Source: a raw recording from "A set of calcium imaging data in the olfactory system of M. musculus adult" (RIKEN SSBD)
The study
The authors use in vivo two-photon GCaMP imaging at several levels of the adult mouse olfactory system (sensory neurons, their axon terminals, mitral/tufted cells) to compare activity during nasal airflow and during odors at several dilutions.

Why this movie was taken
It is a blank (no odor, inferred from the file name) trial in a concentration series with octylamine and 'Pna' (probably phenethylamine). The mouse is tracheotomized, with artificial sniffing at one cycle per 0.6 s (inferred). GCaMP3, brighter when calcium rises, is in mitral/tufted cells (dendrites in glomeruli, inferred). Both panels show the same 509 x 24 µm strip, 0.66 µm per displayed pixel. Top: fluorescence, gray. Bottom: dF/F against the mean of 48-53 s: black no change, red +30%, yellow +80%, white +150% or more, blue -25%, cyan -50%. There are 207 frames, 0.106 s apart, each the mean of 3 scans, covering 48.0-69.8 s of a 73 s recording. Stimulus times are not recorded; odor onset in the companion trials is inferred at about 55 s. Averaging and 4 µm blur limit fast, fine detail; motion and bleaching are not corrected, and no breathing trace is supplied.

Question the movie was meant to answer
Without odor, does the calcium signal in this strip change over time, and if so where and when?

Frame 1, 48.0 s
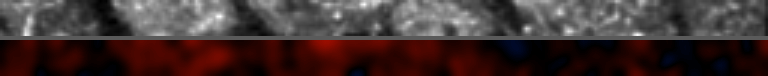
The strip probably crosses the glomerular layer of the olfactory bulb, where mitral and tufted cells spread their apical dendritic tufts. GCaMP3 in these dendrites outlines five or six densely packed patches up to about 100 µm wide, most likely glomeruli, separated by dim gaps where unlabelled juxtaglomerular cells and glia probably sit. From other work, each glomerulus collects axons of sensory neurons expressing one odorant receptor. Their glutamate depolarizes the tufts, and calcium enters through NMDA receptors and voltage-gated channels, while periglomerular and short-axon cells limit the output. Some sensory neurons also respond to the mechanical force of airflow, and a recent study, citing earlier recordings, puts airflow responses in about half of glomeruli (PMC13116878), so artificial sniffing can drive glomeruli without odor. This blank trial asks how much mitral/tufted activity arises from airflow or spontaneous firing.

At this moment the tufts are at a low, uneven calcium level. The second, third and fourth glomeruli sit on average 7-9% above their 48-53 s mean, while the fifth and sixth, including the glomerular edge in the close-up, are near zero. The rise spans whole glomeruli, as shared input would produce, but one frame cannot separate a sniff-locked or spontaneous rise from slow bleaching or slight tissue movement.

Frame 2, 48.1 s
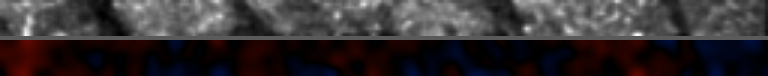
The mitral/tufted tufts that stood above their mean are losing signal together. The second glomerulus drops from about 9% above its mean to zero in 0.1 s, and the third and fourth fall by a similar amount, while the fifth does not change. A fall that differs between glomeruli and is several times larger than the scatter of the trace fits calcium being cleared as a shared input wanes. It is fast but within reach of the sensor: GCaMP3 decays in about 0.2 s in beating heart cells (PMC4630588). A small focus change is another possibility, although the dendrites keep their positions.

The end glomerulus does not follow. It is still about 5% above its mean, and a bright process in it, probably a dendrite, is about 9% above, which suggests its input is timed differently. A sniff-driven signal would have to recur roughly every 0.6 s, about six frames, in the same glomeruli.

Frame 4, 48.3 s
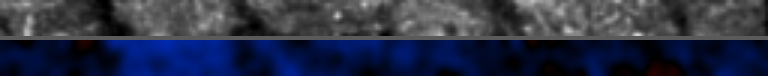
Calcium in the mitral/tufted tufts appears to be falling across most of the strip, most strongly in one glomerulus, the second from the end that holds the bright process. That glomerulus goes from its 48-53 s mean to about 12% below it in two successive steps. The drop fills the tuft up to the dim gaps on either side, while neighbors dip less and the fifth glomerulus stays close to its mean.

A graded fall over about 0.2 s, bounded by one glomerulus, fits GCaMP3 dimming as the tuft's shared sensory input wanes, perhaps between artificial sniffs, with periglomerular inhibition possibly helping.

Dendrites and bright spots keep their positions, arguing against a sideways shift, but a small focus change could still dim the tissue. Recovery in this same glomerulus within the next few frames, repeated every 0.6 s, would support sniff coupling.

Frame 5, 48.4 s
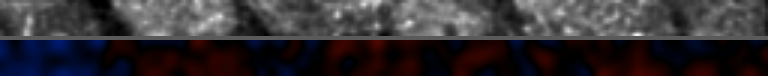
The second glomerulus's mitral/tufted tuft regains its signal in one frame, from about 12% below its mean to 3% above it. Most glomeruli farther along also return to or just over baseline. The end glomerulus with the bright process does the opposite, sinking a little further to about 5% below its mean, and the dim gap between the two roughly marks the divide.

A new burst of airflow-driven sensory input could lift one tuft while its neighbor, fed by a different receptor type, stays low. A 15-point gain in 0.1 s is plausible for GCaMP3, which brightens faster than it dims (rise about 60 ms against decay about 220 ms in heart cells, PMC4630588). The dendrites stay in place to within about 0.2 µm, so a sideways shift does not explain the opposite changes; a slight change of focus is not excluded.

One recovery cannot establish a 0.6 s rhythm, so sniff coupling remains unproven.

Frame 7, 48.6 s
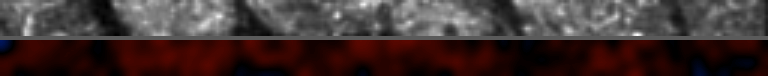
The mitral/tufted tuft of the second glomerulus keeps gaining signal for another frame, reaching about 13% above its mean, then falls to about 8% at 48.6 s. Having climbed from its trough over roughly 0.2 s, it makes a brief, graded wave, bounded by the dim gaps on either side. The middle glomeruli rise less, while the end glomerulus with the bright process lags, reaching its mean and then ending about 4% above it.

A burst of airflow-driven glutamate release could produce such a wave, with the lag reflecting later or weaker sensory input to the end glomerulus. The crest comes about 0.5 s after the elevation at 48.0 s, close to one artificial sniff, but one recurrence is not a rhythm. Most of the strip is now slightly above its mean together, so a rhythmic change of focus has to be kept in mind, but the lag of one glomerulus and the steady position of the dendrites favor neural input.

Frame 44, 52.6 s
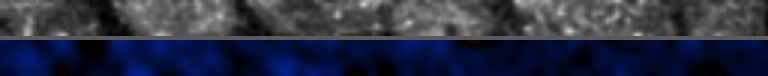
The mitral/tufted tufts are cycling around an unchanged baseline, probably paced by airflow. At 52.6 s most of the strip sits about 5-10% below its mean, which is a low phase of the cycle rather than a lasting drop. In the second glomerulus the signal climbs from about 10% below its mean at 51.9 s to about 12% above at 52.1 s, then falls below baseline again by 52.3-52.4 s. This crest comes about 3.6 s after the one near 48.5 s, and every cycle between them is present, so the rhythm holds at 0.6 s, the artificial sniff period.

The end glomerulus with the bright process again brightens about 0.1 s later, while the fifth changes least. The repeated order strengthens the sniff-coupled reading: mechanosensitive sensory axons probably release glutamate with each airflow pulse, with timing and strength differing between glomeruli. Any rhythmic sideways movement of the dendrites is only about 0.1 µm, too small to make these waves, though a slight focus change could add to them.

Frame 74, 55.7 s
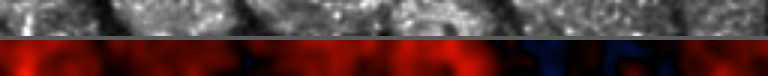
The mitral/tufted tufts keep the 0.6 s rhythm, but at 55.7 s some glomeruli give their largest crest so far. The second glomerulus behaves as before: it crests about 9% above its mean near 55.1 s, falls about 11% below by 55.4-55.5 s and returns to 10% above at 55.7 s. The end glomerulus instead reaches about 17% above its mean, roughly twice any earlier crest, with its bright process near 24%. The fourth reaches about 19% and the third about 12%, also above their earlier range, while the fifth stays at its mean.

This selective boost, less than 1 s after the inferred odor time, could mean that a change in the air stream added to the usual sniff-driven glutamate release in glomeruli whose receptors sense it. The end glomerulus rises here together with the second, without its usual delay of about 0.1 s, as an extra input arriving on the same sniff would produce. A tissue tilt fits poorly, because the unaffected fifth lies between the boosted fourth and the sixth, which also rises to about 9%. One large crest cannot show whether a lasting change has begun.

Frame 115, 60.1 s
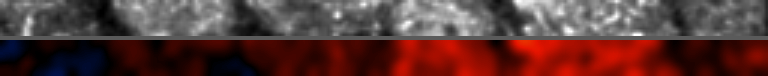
Several glomeruli's mitral/tufted tufts have entered a sustained higher calcium level, the first lasting change here. The fourth leads: within about 0.2 s after 56.1 s it jumps from 6% to 36% above its mean, and its crests stay near 30-40%. The fifth starts on the same sniff but builds over three cycles to crests near 34% at 57.6-58.2 s, then slowly declines, with a floor of about 14% and a crest of about 23% by 60 s. The third and sixth join more weakly, with crests up to about 23% and 17%. The second keeps its usual swing, and the end glomerulus sinks to about 4% below its mean.

Calcium entry that outlasts single sniffs suggests a stronger tonic sensory input. In the fourth and fifth the sniff-paced swing also grows, roughly 1.7-fold and twofold, while the second's does not, so the drive in these tufts itself has strengthened and movement is an unlikely cause. Lateral inhibition might lower the end glomerulus. In companion odor trials of this strip, responses start at about 55.1-56.4 s, so this onset falls in the stimulus window. Residual amine, another odorant in the line or a changed airflow therefore seem likelier than spontaneous activity. Dendrites in the fifth stand out more because they are brighter; they have not moved.

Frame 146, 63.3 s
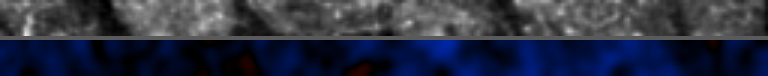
The sustained calcium rise in the mitral/tufted tufts has ended. The fourth and fifth glomeruli still crest at about 30% and 20-25% until 61.1 s, reach only 17% and 12% at 61.7 s, and are at or below their means by 62.1 s. The third and sixth fall back with them. The fifth then stays about 2-9% below its mean for the whole cycle, and the fourth only just passes its mean at crests.

As the episode ends, the end glomerulus gives one isolated burst, about 11% above its mean with its bright process near 19% at 61.8-61.9 s, its largest since 55.7 s. These two bursts, about 6 s apart, bracket the episode like on and off transients. In companion odor trials of this strip the same glomerulus often peaks near 61.6 s and the fifth loses much of its response by about 62 s, so the ending also matches the stimulus window. That makes a spontaneous episode less likely, but does not separate residual odorant from an airflow change.

The fast rhythm outlasts it. The second glomerulus climbs to about 12% above its mean at 62.9 s and falls about 11% below by 63.2 s, and the end glomerulus peaks about 0.1 s later. The fifth's undershoot might reflect adapted input, lingering inhibition or, in small part, bleaching.

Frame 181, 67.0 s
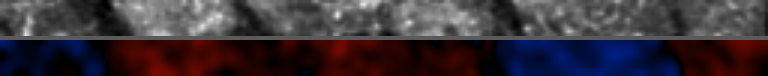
The airflow-paced rhythm persists in the mitral/tufted tufts, while the fifth glomerulus has settled into a low state. The second glomerulus crests about 8% above its mean at 66.5 s, falls about 14% below by 66.8 s and is back at 8% above at 67.0 s, a swing much as before the slow episode. The end glomerulus again peaks about 0.1 s later. The fourth now passes its mean by 6-7% at crests, up from barely reaching it around 63.6 s.

The fifth stays about 5-11% below its mean, even when the fourth and sixth on either side rise, but it still swings slightly with each sniff, as it did before the episode. The other glomeruli average only about 1-3% below their means, so bleaching can explain only a small part. In companion trials of this strip the fifth also drops about 8-14% below its mean after 'Pna' (probably phenethylamine), but not after octylamine. Sensory input to this glomerulus may have adapted after the episode, or periglomerular inhibition may persist; GCaMP alone cannot separate them. After a 30 s odor, reduced glomerular responses have been traced mainly to the sensory neurons (PMC4585128).

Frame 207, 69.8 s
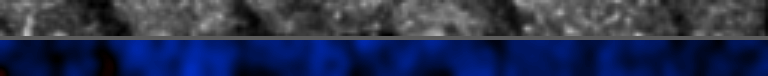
The airflow-paced rhythm continues to the end, and the strip-wide low at 69.8 s is one of its troughs, not a late loss of activity. The second glomerulus's mitral/tufted tufts climb from about 13% below their mean at 69.2-69.3 s to 8% above at 69.5 s, then fall back by 69.8 s. The end glomerulus peaks about 0.1 s later, as the second is already falling, which suits sensory inputs with different timing.

The fifth glomerulus stays about 7% low on average, so its depression has lasted several seconds, probably through adapted input or persistent inhibition. Its small swing with each sniff is as large as before the slow episode, so airflow still reaches it.

At troughs the glomeruli dim as whole units and no dendrite brightens, so the rhythm is not tissue sliding sideways through the strip. The one clear slip is brief, about 0.5 µm near 68.6 s. Without odor, this strip thus shows a fast rhythm, most likely sniff-paced input, plus one slow, glomerulus-specific rise and fall, strongest in the fourth and fifth; its source remains unresolved.

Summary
Airflow or odorant in the nose excites olfactory sensory neurons, whose axons release glutamate onto mitral/tufted tufts within glomeruli. Calcium then enters the tufts and brightens GCaMP3, while periglomerular cells limit the response. The strip probably crosses about six glomeruli.

From 48 to about 55.5 s, the tufts cycled around an unchanged baseline every 0.6 s, the artificial sniff period. The second glomerulus swung most, from about -12% to +12%. At 55.7 s the end, third and fourth glomeruli gave an unusually large crest. From about 56.2 s the fourth jumped to about 36-39% and the fifth built up to about 34% by 57.6 s; both averaged about 20% above their means until near 61.9 s. The third and sixth rose less (about 7%), the second barely changed and the end glomerulus dipped. All were back at or below their means by 62.1 s, just after a second burst in the end glomerulus at 61.8-61.9 s. Afterwards the fifth stayed about 7% low until 69.8 s, while the rhythm continued throughout.

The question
The movie answers where and when: without intended odor, calcium signal changes in two ways. A 0.6 s rhythm runs through the whole strip and the whole record, strongest in the second glomerulus. A slow episode, strongest in the fourth and fifth glomeruli, lasts from about 56.2 to 62.0 s, with bursts in the end glomerulus at its two edges and a mild depression of the fifth after it.

The causes are only partly resolved. Movement is unlikely to make most of the rhythm: the dendrites shift sideways only about 0.1 µm with each cycle, glomeruli brighten as whole units, and in a companion odor trial of this strip the rhythm almost vanishes in the sixth glomerulus during odor while the second keeps most of its own. A small focus change may still add to it, and no breathing trace proves sniff coupling. The slow episode falls within the window of odor responses in the companion trials, which begin at about 55.1-56.4 s and mostly collapse or peak around 61.5-62 s. This favors something delivered with the blank stimulus over spontaneous activity. Residual odorant, another odorant in the line and a change in airflow remain possible. The sizes are lower limits, because the detector offset was not subtracted.

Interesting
1. The blank behaves like a stimulus. Its episode lasts about 5.8 s, and the end glomerulus bursts about 6 s apart at its start and end. Its pattern is not a scaled copy of the four odor trials compared, because the third glomerulus joins at onset in none of them. I am fairly confident of the timing, unsure whether an odorant or a pressure step is responsible. Valve records, repeated blanks, clean tubing and a no-valve control would test this.

2. The sniff-paced swing grows with the slow drive: roughly 1.7-fold in the fourth glomerulus and twofold in the fifth, with no change in the second. The fifth then sits about 7% low, as it does after 'Pna' (probably phenethylamine) but not after octylamine in companion trials. Receptor adaptation or periglomerular inhibition could follow the drive. I am confident of the pattern and unsure of the mechanism. Imaging sensory terminals alongside tufts, with GABA receptors blocked, could separate them.

3. The end glomerulus peaks on average about 0.09 s after the second, though not at 55.7 s. The same order, with delays of about 0.04-0.09 s, appears in four companion trials. Different receptor types may respond at different sniff phases. Confidence is moderate, because the delay is shorter than one frame and no sniff trace is available. A calcium-insensitive red marker, faster scanning and altered or stopped sniffing would test it.

